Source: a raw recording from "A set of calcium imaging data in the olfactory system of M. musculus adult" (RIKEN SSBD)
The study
In vivo two-photon GCaMP imaging of the adult mouse olfactory system (sensory neuron cell bodies, their axon terminals in glomeruli, and mitral/tufted cells). The collection was made to compare activity during nasal airflow (natural breathing, artificial sniffing or continuous flow) and during odors at several dilutions.

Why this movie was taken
It is one odor trial of many, not chosen for what it shows, and may be uneventful. Living, tracheotomized mouse; GCaMP3 in mitral/tufted cells (dendrites in glomeruli, inferred); beta-citronellol 1:100 (dilution inferred from the file name); artificial sniffing, one cycle per 0.6 s (inferred). Stimulus times are not recorded; onset at about 55 s is inferred from other trials sampled in the series, and the offset is unknown. Both panels show the same 509 x 509 µm field, 1.99 µm per pixel. Left: fluorescence in gray. Right: dF/F against the mean of 48-53 s; black no change, red +30%, yellow +80%, white +150% or more, blue -25%, cyan -50%. 88 frames, 0.429 s apart, 39.9 to 77.3 s of an 81 s recording. A 3-frame running mean blurs timing; right panel blurred by 4 µm; detector offset not subtracted; no motion or bleaching correction. Single sniffs are not resolved; fast flicker or banding may be aliasing.

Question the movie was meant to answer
Does fluorescence change around the inferred odor time, and if so where, in which direction, and for how long?

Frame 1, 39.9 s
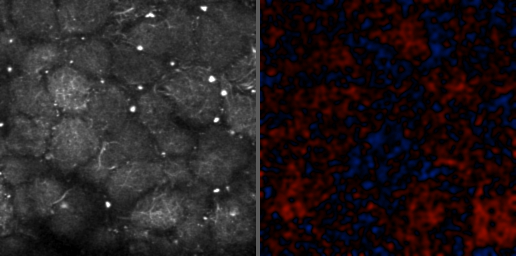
The glomerular layer of a living mouse's olfactory bulb fills this field: rounded glomeruli, many roughly 70-100 µm across, packed together with darker gaps between them. In each glomerulus, axons of sensory neurons expressing one odorant receptor release glutamate onto mitral and tufted cell tufts, while periglomerular and short-axon cells shape that input by inhibition, as known from other work. GCaMP3, inferred to be in the mitral/tufted cells, reports their calcium, so the fine bright strands inside several glomeruli are probably dendritic branches. The compact bright spots between glomeruli are of uncertain identity.

With the trachea opened, airflow through the nose is set by artificial sniffing, which by itself can drive sensory neurons mechanically. Beta-citronellol should add input only where receptors bind it, and inhibition could lower activity elsewhere.

About 15 s before the inferred odor onset, the network is near its resting level. Most tufts differ little from the 48-53 s reference, but some glomerulus-sized patches are modestly higher and a central group slightly lower. Those patches may reflect ongoing or sniff-driven activity that varies among glomeruli, though slow drift or bleaching could contribute, and one frame cannot separate these. Resting brightness also differs among glomeruli, which may reflect indicator expression, focal depth or baseline calcium.

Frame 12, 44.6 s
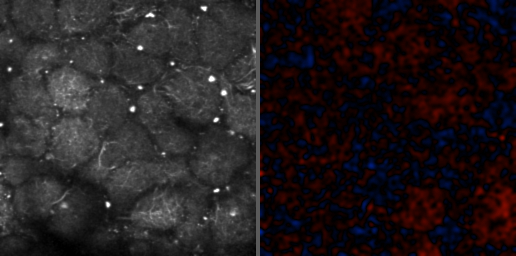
The resting network keeps fluctuating glomerulus by glomerulus, with no sustained, field-wide change, as expected about 10 s before the inferred odor onset. At 40.8 s the mitral/tufted tufts of one bright glomerulus and a smaller neighbour sit about 10% above reference, then return close to it by 43.8-44.6 s. A third glomerulus nearby, raised only about 5%, settles more slowly. The large upper right-centre glomerulus and a dim neighbour up and left of it rise by about 7% near 42.9 s, and the lower-right group loses its elevation and regains it by 44.6 s.

These fluctuations are out of step and partly follow glomerular borders, so bleaching alone, suggested earlier, explains them poorly. Mitral and tufted cells of one glomerulus share sensory input and are coupled in their tufts, as known from other work, so they probably rise and fall together. Spontaneous bursts or uneven sniff-driven input could be the source, though aliased sniffing could contribute. An odor response must exceed this background of roughly 10% or outlast it.

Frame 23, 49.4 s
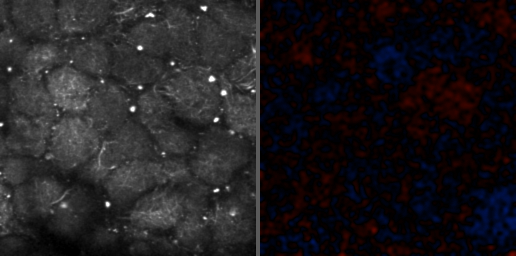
The resting network is still fluctuating one glomerulus at a time, several seconds before the inferred odor onset. The mitral/tufted tufts of the lower-right glomerulus stay modestly raised, with some waver, until 47.6 s, then drop slightly below reference by 48.5-49.4 s. The strand-rich glomerulus to their left also goes from raised to slightly low at 48.5 s, but is close to reference again by 49.4 s. The large glomerulus in the upper right-centre does the opposite: it loses its elevation by 46.3 s and regains it by 48.5-49.4 s, while a dimmer neighbour dips.

Such separate timing argues against one bulb-wide drive or bleaching. Each glomerulus probably follows its own sensory input and local excitability; a lull in firing could explain the drops, and inhibition between glomeruli is possible but untested here. Frames from 48 s fall within the reference period, so their smaller deviations do not show that the network has quieted.

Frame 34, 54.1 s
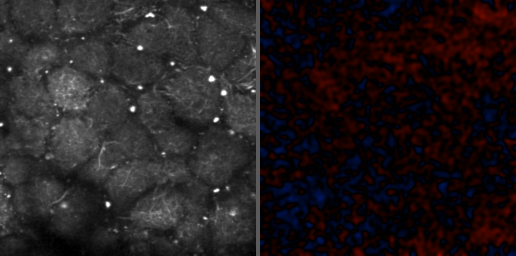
The resting network is still fluctuating locally, and no response that could be assigned to beta-citronellol has appeared by 54.1 s, just before the inferred onset. The mitral/tufted tufts of the large upper right-centre glomerulus lose their elevation by 51.1 s, fall modestly below reference at 51.9-52.4 s, then recover. Its dim neighbour reverses earlier, from a dip at 49.4 s to a small rise at 51.1 s. The lower-right glomerulus goes from low to modestly raised by 51.9 s and mostly stays there, while the strand-rich glomerulus and tissue along its upper edge rise only briefly near 53.2 s.

These opposite swings suggest separate changes in local drive, though lateral inhibition remains untested. By 54.1 s a weak rise spans several glomeruli in the upper right, while the lower left is slightly low. It crosses glomerular borders, so shared sniff-driven input, neuropil signal, or a small focus or aliasing effect could explain it; only persistence or growth would favour an early odor response.

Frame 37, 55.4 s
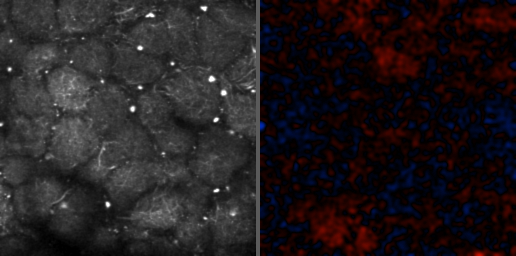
The mitral/tufted tufts of a few glomeruli become slightly more active around the inferred odor onset, while the broad upper-right rise breaks up instead of growing, which weakens it as an early odor response. Within that region, one dim glomerulus up and left of the large upper right-centre one rises from 54.5 s and stays about 8% above reference to 55.4 s. In the lower left, the dark glomerulus containing a compact bright spot and smaller tissue beside it go from reference level to about 6-9% above it in one step at 55.4 s. The lower-right glomerulus mostly loses its elevation.

Such a patchy pattern would fit beta-citronellol beginning to drive sensory axons of a few receptor types, whose glutamate depolarizes the matching tufts. But both rises are no larger than the earlier spontaneous swings of roughly 10%, and the lower-left one spans one frame. The running mean also blurs its start, so only persistence or growth would identify an odor response.

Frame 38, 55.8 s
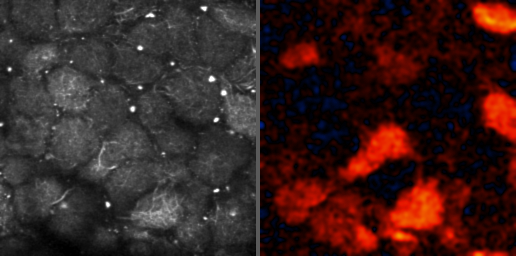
Beta-citronellol has probably begun to drive the bulb: within one frame, the mitral/tufted tufts of a select set of glomeruli rise together, well beyond the earlier spontaneous swings of about 10%. Calcium climbs roughly 30-40% in the strand-rich glomerulus, whose dendritic strands visibly brighten, in a central glomerulus and its adjoining dendrite-bearing tissue, and at the right edge. The upper-right corner and a small patch below the strand-rich glomerulus rise slightly further, to about 45%, while two left-hand glomeruli rise by just under 20%.

The large upper right-centre glomerulus and two bright left-hand ones stay near reference. Sharp borders and silent neighbours fit glutamate release from axons of only some receptor types; a focus shift or general airflow change would explain this pattern poorly. The running mean probably hides an even steeper rise.

The lower-left increase at 55.4 s persists and roughly doubles, to about 15%, so it was probably the first sign of the response; if each frame is scanned from the top, the lowest tissue is sampled last and meets a new input first. The dim upper glomerulus stays weak, near 12%, and ambiguous. Slight dips elsewhere match the background and do not establish inhibition.

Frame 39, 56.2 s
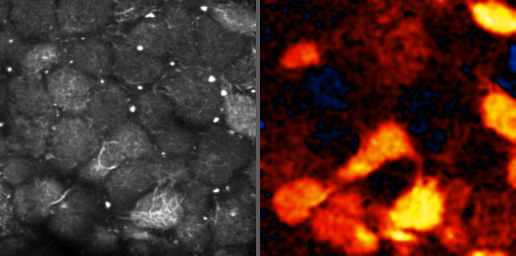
The response to beta-citronellol strengthens in the same glomeruli rather than spreading across the layer, supporting input through a limited set of receptor types. Mitral/tufted calcium reaches about 90-95% above reference in the strand-rich glomerulus and the upper-right corner, and about 60-65% at the right edge and in the central glomerulus with its dendrite-bearing tissue. The lower-left glomerulus more than doubles its rise, to roughly 45%, and the thick process at its border brightens too, probably a primary dendrite carrying calcium out of the tuft. Its darker neighbour and the small upper-left glomerulus climb less, to about 30-40%.

These unequal amplitudes probably reflect receptor affinity and local inhibition. Much of the climb need not be new activity: the running mean would spread one abrupt jump over successive frames in steps about as large as the two seen so far. Continued firing and slow GCaMP3 kinetics could add to it.

The upper of the two bright left-hand glomeruli and tissue at the right edge now slip below reference, by only about 3%. Lateral inhibition could do this, but earlier swings were larger, so persistence is needed.

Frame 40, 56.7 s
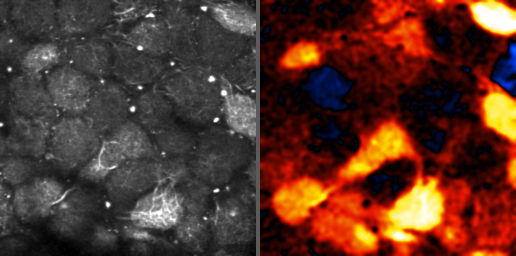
Beta-citronellol now appears to push mitral/tufted tufts in both directions, exciting some glomeruli and suppressing others. Calcium reaches nearly 130% above reference in the strand-rich glomerulus, passes the 150% limit of the display in the upper-right corner, and nears 100% at the right edge; the central, lower-left and small upper-left tufts reach about 60-70%, and the lower-left's dark neighbour about 40%. Three rises of similar size in three frames are what the running mean would make of one abrupt jump, so the true onset was probably faster still. In the upper centre, a bounded rise of about 40% emerges above the dim glomerulus left ambiguous earlier, which itself stays near 14%; the two are separate glomeruli. The newcomer lags the others by about a frame, part of which line-by-line scanning could produce.

The upper bright left-hand glomerulus deepens its dip to about 6% and fills its whole outline, and the right-edge tissue falls by about 10%, up to 20% locally, directly beside a strongly active glomerulus. The sharp borders favour real suppression over background fluctuation. Periglomerular and short-axon cells could be silencing ongoing tuft activity. Reduced sensory input would look the same, and in other work suppressed mitral/tufted calcium usually came with reduced glutamate (PMC8059884).

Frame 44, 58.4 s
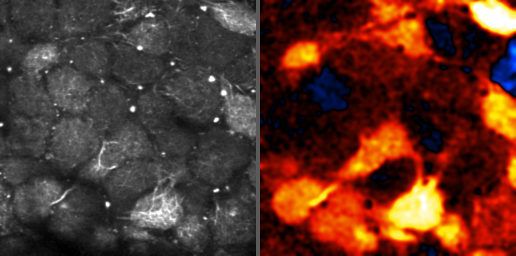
The odor response moves from a shared rise into a phase where each glomerulus follows its own course. Mitral/tufted calcium stays near 125% in the strand-rich glomerulus and above the display limit in the upper-right corner, but sags in the central glomerulus (from about 75% to 55%), at the right edge (from about 100% to 75%), and in the patch below the strand-rich glomerulus (from about 120% to 80%). Receptor adaptation, presynaptic inhibition of sensory axons or local interneurons could cause this early decline, which bleaching would not confine to some glomeruli.

Others are still recruited: the upper-centre glomerulus climbs to roughly 55%, tissue above it at the top edge does the same, and a small glomerulus at the strand-rich one's lower right rises steadily to about 85%. Tissue just above it loses half its weak 25% rise by 57.5 s and nearly all of it by 58.4 s. The lower-left glomerulus's thick process, near 70%, now outshines its slightly falling tuft, consistent with calcium building up in a primary dendrite under sustained firing.

Suppression persists in the upper left-hand glomerulus, at about 5%, and deepens to about 14% in the right-edge tissue. A further patch beside the upper-right corner falls only a few percent below reference by 58.0-58.4 s, which does not yet exceed the background. The large upper right-centre glomerulus drifts up to about 8%.

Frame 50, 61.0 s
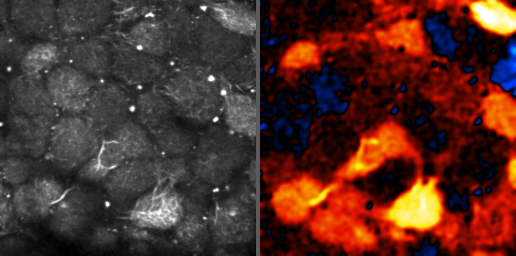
The odor response is now fading unevenly, with some glomeruli dropping quickly and others holding. The small glomerulus at the strand-rich one's lower right, a late recruit, peaks near 100% at 59.2-59.7 s, then loses most of its rise by 61.0 s, and the tissue at the top edge falls by half. The upper-centre, right-edge and small upper-left tufts sag gradually to about 50%, and the strand-rich one eases to about 105%, while the upper-right corner stays strongest. Receptor adaptation and interneuron inhibition could both contribute; odor offset is not excluded, but these separate time courses argue against a single shared cause.

In the central glomerulus, the thick curved dendrite holds at about 65-70% and so increasingly stands out above its declining tuft. Such large dendrites could keep receiving spikes or clear calcium more slowly.

The large upper right-centre glomerulus climbs to 13-20%, above its own pre-odor swings of about 7%, so it may be weakly and variably recruited.

Suppression holds in the upper left-hand glomerulus and right-edge tissue and reaches about 8% beside the upper-right corner. Tissue just above the fading small glomerulus and an area along the left edge drift only about 2-5% below reference, too little to call inhibition. Slight tissue movement may explain the tiny dips beside bright spots.

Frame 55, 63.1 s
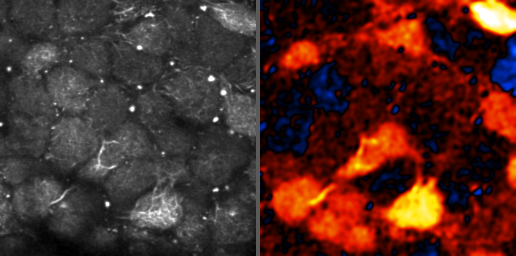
The excited glomeruli keep active but decline slowly, and no abrupt drop marks an odor offset. Mitral/tufted calcium eases from just over 100% to about 94% above reference in the strand-rich glomerulus and by roughly 5-15 points in the lower-left, right-edge and small upper-left tufts, while the upper-right corner barely changes. GCaMP3 signals usually decay within about a second, so such persistence probably reflects continuing input and firing. Gradual adaptation of sensory neurons or tightening inhibition could explain the sag. The thick central dendrite holds near 65%, within its flicker, while the lower-left one dims from about 69% to 56% along with its tuft.

The large upper right-centre glomerulus reaches about 20% at 61.4-61.8 s, well above its pre-odor swings, then relaxes to about 9% by 63.1 s; variable sniff-driven or weak odor input could do this. The lower-right glomerulus also loses about a third of its modest rise.

Suppression persists in the upper left-hand glomerulus and right-edge tissue. The glomerulus between the central and strand-rich ones stays at reference, a silent neighbour with no measurable inhibition. The patch beside the upper-right corner partly recovers, so these dips also differ in timing.

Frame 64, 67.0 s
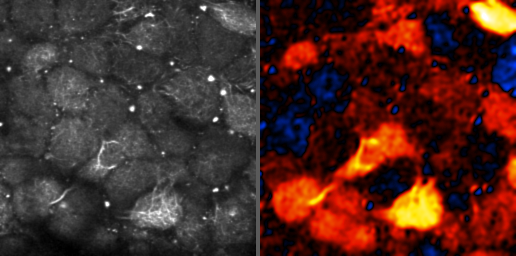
Beta-citronellol's excitation continues in the same glomeruli more than 11 s after its inferred onset, and it is weakening unequally. Mitral/tufted calcium slips to about 30-37% above reference in the upper-centre, small upper-left and right-edge tufts and in the lower-left glomerulus's dark neighbour. The strand-rich glomerulus holds near 90%, and the upper-right corner stays strongest. Response strength does not predict this endurance: the right edge and the patch below the strand-rich glomerulus began at 100-120% yet keep only about a quarter or less, while the weaker lower-left tuft keeps about 70%. Each glomerulus therefore probably has its own rate of sensory adaptation or its own local inhibition.

The central glomerulus's thick dendrite stays at about 60-70%, with no change beyond its flicker, as its tuft settles near 40-45%. Continued spiking would sustain this better than slow clearance, which would decline.

Suppression outlasts single swings in the upper left-hand glomerulus and right-edge tissue, and strengthens along the left edge to about 7%. The patch beside the upper-right corner dips again, to about 7%. The large upper right-centre glomerulus climbs back to about 14% by 67.0 s, again more than before the odor.

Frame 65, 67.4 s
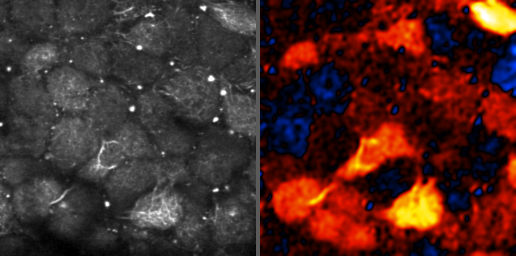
The odor response is essentially unchanged over this single step: the same glomeruli stay excited and the same ones stay suppressed, with no shared drop that would mark odor offset. Mitral/tufted calcium eases by at most several percent in the strand-rich, central and right-edge tufts, continuing the slow sag, while the upper-right corner and the thick dendrites hold. Sustained sensory input with gradual adaptation or inhibition still explains this best.

The dips are slightly fuller. The upper left-hand glomerulus is below reference over more of its outline, and the tissue just right of the strand-rich glomerulus, already slightly low since about 59.7 s, deepens to about 6%. Such a lag behind excitation would fit interneurons still restraining weakly driven tufts, but changes this small over one frame are within the background flicker. The large upper right-centre glomerulus stays raised at about 17%, more than twice its largest pre-odor swing, so weak drive to it is plausible.

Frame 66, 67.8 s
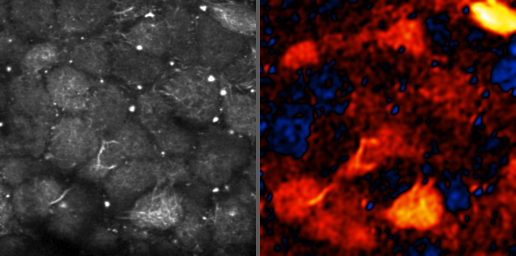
Excitation now drops in most of the responding glomeruli together, the first shared fall since the response began and a plausible sign that beta-citronellol is leaving. In one step, mitral/tufted calcium falls from about 80% to 57% above reference in the strand-rich glomerulus and from about 40% to 20% in the central one. The right-edge tuft loses about two thirds of its rise, and the lower-left, its dark neighbour and the upper-centre glomerulus also dim. This synchrony departs from the earlier staggered sag and suggests loss of sensory drive, with GCaMP3 decay and the running mean stretching the fall; a brief airflow change remains possible until the drop continues.

The thick central and lower-left dendrites fall in nearly the same proportion as their tufts, by about 40% and 30% of their signal, as expected if spiking stops throughout the cell. The upper-right corner and other upper glomeruli dim least, but if each frame is scanned from the top, their fall would be caught late, so this need not be biology.

Suppression does not lift everywhere at once: it deepens to about 10% and widens just right of the strand-rich glomerulus, persists along the left edge, and eases slightly in the upper left-hand glomerulus and right-edge tissue. Inhibition could outlast excitation there.

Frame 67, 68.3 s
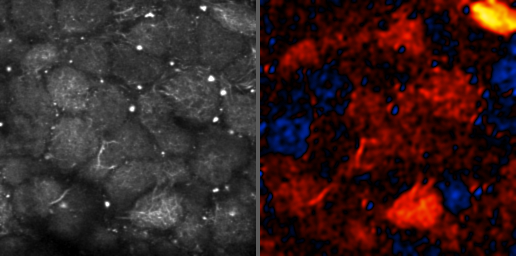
Excitation keeps collapsing in the same glomeruli, so the synchronous fall now looks like loss of beta-citronellol drive rather than a one-frame airflow change, though the odor offset was not recorded. Mitral/tufted calcium drops from about 57% to 35% above reference in the strand-rich glomerulus, the central and lower-left tufts fall to roughly 10-15%, and the right-edge tuft has already reached reference. With sensory glutamate release waning, firing probably stops and GCaMP3 decays.

The thick central and lower-left dendrites fall just as steeply, to about 20%, having lost nearly the same share of their signal as their tufts; slower clearance in thick dendrites is therefore not evident. The upper-right corner dims from about 105% to 80% and stays strongest, and the upper-centre and small upper-left glomeruli also trail by under a frame, a delay that scanning from the top of the field could create without any residual odor.

Suppression does not lift with excitation: it persists along the left edge, just right of the strand-rich glomerulus and, at about 10%, in the right-edge tissue. Lingering inhibition is plausible. The large upper right-centre glomerulus stays near 17%, above its pre-odor range, while its odor-driven neighbours fall.

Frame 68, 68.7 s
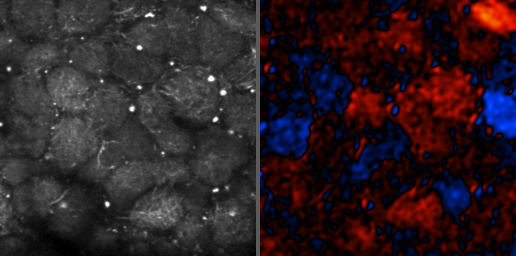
The mitral/tufted tufts that beta-citronellol excited are now returning to rest, and some overshoot it, which strengthens the case that odor drive has ended. Calcium roughly halves again in the strand-rich glomerulus, to about 15% above reference. The upper-right corner falls steeply, to just under 40%, and the small upper-left tuft reaches or slightly passes baseline. The thick central and lower-left dendrites have nearly lost their signal together with their tufts.

The central glomerulus slips about 5% below reference, and the right-edge glomerulus excited earlier drops to about 20% below. Decay of GCaMP3 alone would stop at baseline; the undershoot probably means that ongoing, perhaps sniff-driven firing is suppressed by lingering inhibition, adapted sensory axons or after-hyperpolarization.

Suppression also persists at the left edge, in the upper left-hand glomerulus and right of the strand-rich one, while the tissue above the right-edge glomerulus, low throughout the odor, recovers to within a few percent of reference. The large upper right-centre glomerulus holds near 16%, and tissue on its lower-left side rises from near reference to about 10%. Release from inhibition could do this, but the rise is small and brief so far.

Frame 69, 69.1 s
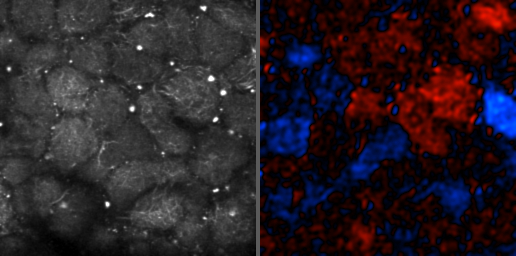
The odor-driven excitation is nearly over, and the undershoot is spreading through glomeruli that beta-citronellol had excited. Mitral/tufted calcium returns close to baseline in the strand-rich glomerulus and falls to about 25% above it in the upper-right corner. The small upper-left glomerulus drops to about 15% below reference, the lower-left tuft is back near reference with its thick process slightly below, and the dips deepen in the central glomerulus, to about 8-10%, and at the right edge, to about 25%.

Because several previously driven glomeruli overshoot within their own borders, a lasting effect of their own activity, such as adapted sensory axons, after-hyperpolarization or local inhibition, probably lowers their ongoing firing. The strongest responders have not yet undershot, so response size alone does not set the timing.

The right-edge tissue suppressed during the odor is now fully back at reference, just as the glomerulus below it sinks. The upper left-hand glomerulus stays about 6% low, and the left edge and the tissue right of the strand-rich glomerulus also stay low. The large upper right-centre glomerulus holds near 16% and tissue on its lower-left side near 13%, above their pre-odor swings; release from inhibition is possible.

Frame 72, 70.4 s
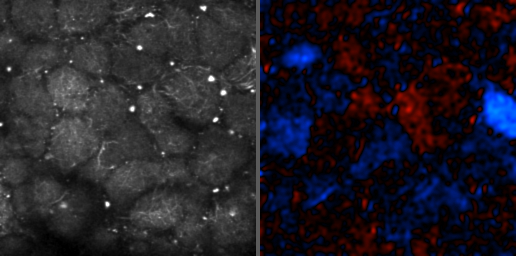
The odor-driven excitation has all but ended, and previously driven glomeruli now sit at or below rest, with the undershoot holding in most of them. Mitral/tufted calcium in the upper-right corner falls to about 10% above reference. The strand-rich glomerulus stops near baseline, about 4% low with faint patches below it, so the strongest responders show little undershoot of their own yet.

The right-edge glomerulus remains nearly 30% low and the small upper-left one about 20% low, while the central dip eases only slightly, to about 8%. The thick lower-left dendrite also sits about 10% below reference although its tuft does not, which suggests that output firing may be reduced. Outlasting GCaMP3 decay, these dips fit slow recovery of adapted sensory axons or persistent inhibition.

The rise in the large upper right-centre glomerulus and the tissue above it subsides to about 5% by 70.0-70.4 s, while its lower-left neighbour stays raised by nearly 10%. This brevity argues against lasting disinhibition, though a brief rebound is not excluded.

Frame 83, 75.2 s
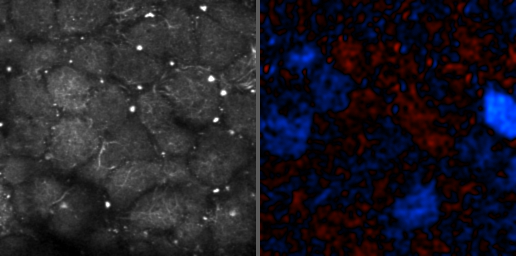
The undershoot now reaches one of the strongest responders: the strand-rich glomerulus, about 4% low at 70.4 s, sinks gradually to 8-9% below reference by 72.1 s, when the dip fills most of its outline, and is roughly 12% low at 75.2 s. Strong drive did not spare this glomerulus but may have delayed its dip, perhaps because slowly clearing calcium masked reduced firing. The upper-right corner, driven harder still, only settles to within a few percent of reference, so undershoot does not follow response strength.

Recovery elsewhere is uneven. The right-edge glomerulus stays about 27% low, the small upper-left one eases from about 20% to 14%, and the central tuft and thick lower-left dendrite move to within about 5% of reference. Such long, glomerulus-specific dips outlast GCaMP3 decay and favour slow recovery of adapted sensory axons, or prolonged inhibition, over bulb-wide drift. In other work, adaptation after 30 s of odor lasted minutes and was traced to the sensory neurons (PMC4585128).

The left edge remains about 9% low. The upper left-hand glomerulus wavers just below reference and dips again to about 7% at 75.2 s. The large upper right-centre glomerulus returns to its resting range and its neighbour fluctuates, which does not support lasting disinhibition.

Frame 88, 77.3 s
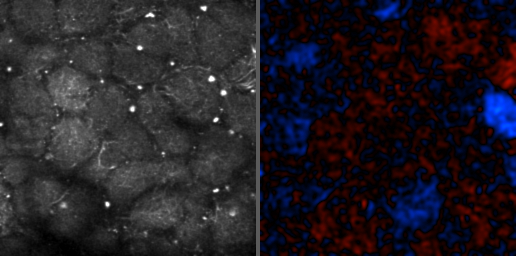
The bulb is settling into its resting flicker, but several glomeruli driven by beta-citronellol have not recovered by the end of the movie. Mitral/tufted calcium in the right-edge glomerulus has recovered only from about 27% to 22% below reference, more than 8 s after its dip began. The strand-rich and small upper-left tufts remain about 10% low. Dips this long and sharply confined still fit slowly recovering sensory axons or prolonged local inhibition.

The left edge also stays low, although its dip thins. The upper left-hand glomerulus deepens its dip to about 11% at 76.4 s, then largely returns to reference by 77.3 s. This late swing is larger than its dip of about 6% during odor, which makes that earlier suppression less certain to be odor-driven, though it lasted much longer.

Weak rises fade beside the large upper right-centre glomerulus and appear around the lower bright left-hand one, then in the upper right, where the tissue suppressed during odor ends about 14% above reference. This shifting pattern resembles the pre-odor fluctuations more than a bulb-wide rebound.

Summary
In each glomerulus, sensory axons carrying one receptor type excite mitral/tufted tufts, while local interneurons restrain them (known from other work). From 39.9 to about 54 s, the GCaMP3-reported calcium of single glomeruli wavered by up to about 10% and out of step, probably reflecting ongoing or sniff-driven input. At 55.4-55.8 s, a select set of tufts rose together, as expected if beta-citronellol bound only some receptor types. The rise, spread by the running mean over three similar steps, took the strand-rich glomerulus past 100% above reference by 56.7 s and the upper-right corner past 150%. Two regions fell below reference from about 56.5 s, through inhibition or reduced input.

Excitation then sagged unevenly; the right edge lost about three quarters of its response while the lower-left tuft kept two thirds. From 67.8 s driven glomeruli and their thick dendrites fell together, suggesting loss of odor drive. Several then undershot rest, from 68.7 s in the central and right-edge glomeruli and more gradually, from about 70 s, in the strand-rich one. The right-edge dip lasted to 77.3 s. Small lags of upper glomeruli at onset and offset match scanning from the top of the field.

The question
Yes: fluorescence changes around the inferred odor time, in both directions. Increases begin at 55.4-55.8 s in roughly a dozen glomeruli or patches, peak from about 40% to over 150%, and mostly last about 12 s before a shared fall from 67.8 s (frames 55.8, 63.1, 68.3 s); a few fade sooner. Decreases are smaller: about 15% in the tissue above the right-edge glomerulus, 5-7% in the upper left-hand glomerulus and, later, 5-10% at the left edge. After 68.7 s, driven glomeruli themselves dip, some until the end (77.3 s).

The movie answers direction, place and duration of the rises clearly, but cause only partly, since stimulus times are unrecorded. Two further trials of the same field repeat the main rises, these decreases and the undershoots, with onset about one frame earlier. The weak activation of the large upper right-centre glomerulus (to about 20%) and the late peak of the small glomerulus beside the strand-rich one are not repeated and are probably trial-specific.

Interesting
1. Glomeruli excited by the odor later dip below rest; the right-edge one stays about 22-29% low for over 8 s, and by similar amounts in both other trials. Adapted sensory axons, lasting inhibition or after-hyperpolarization could suppress sniff-driven firing. Adaptation has been traced to sensory neurons in one study (PMC4585128) and to the bulb itself in another (PMC8474650). I am confident of the dip, not its cause. Imaging axon terminals in the same glomeruli, with and without GABA receptor blockers, would help separate these.

2. Upper right-edge tissue falls within about a frame of the glomerulus beside it being excited, then recovers as that neighbour undershoots, in all three trials. Yet it stays about 15% low while the neighbour sags from about 100% to 30%, so inhibition from that neighbour alone, in proportion to its activity, fits poorly. In other work suppressed mitral/tufted calcium usually came with reduced glutamate (PMC8059884), and strong lateral inhibition was scarce (PMC6367436), so less sensory input is a serious alternative. Glutamate imaging on the tufts and silencing of short-axon or periglomerular cells could test it.

3. The thick central dendrite holds at about 60-70% while its tuft sags from about 73% to 40%, also in the other trials, but dendrite and tuft fall together at offset. Continued spiking explains this better than slow calcium clearance, which would leave a lag. Identity as a primary dendrite is inferred. Faster imaging with somatic recording and dendrite tracing would decide.

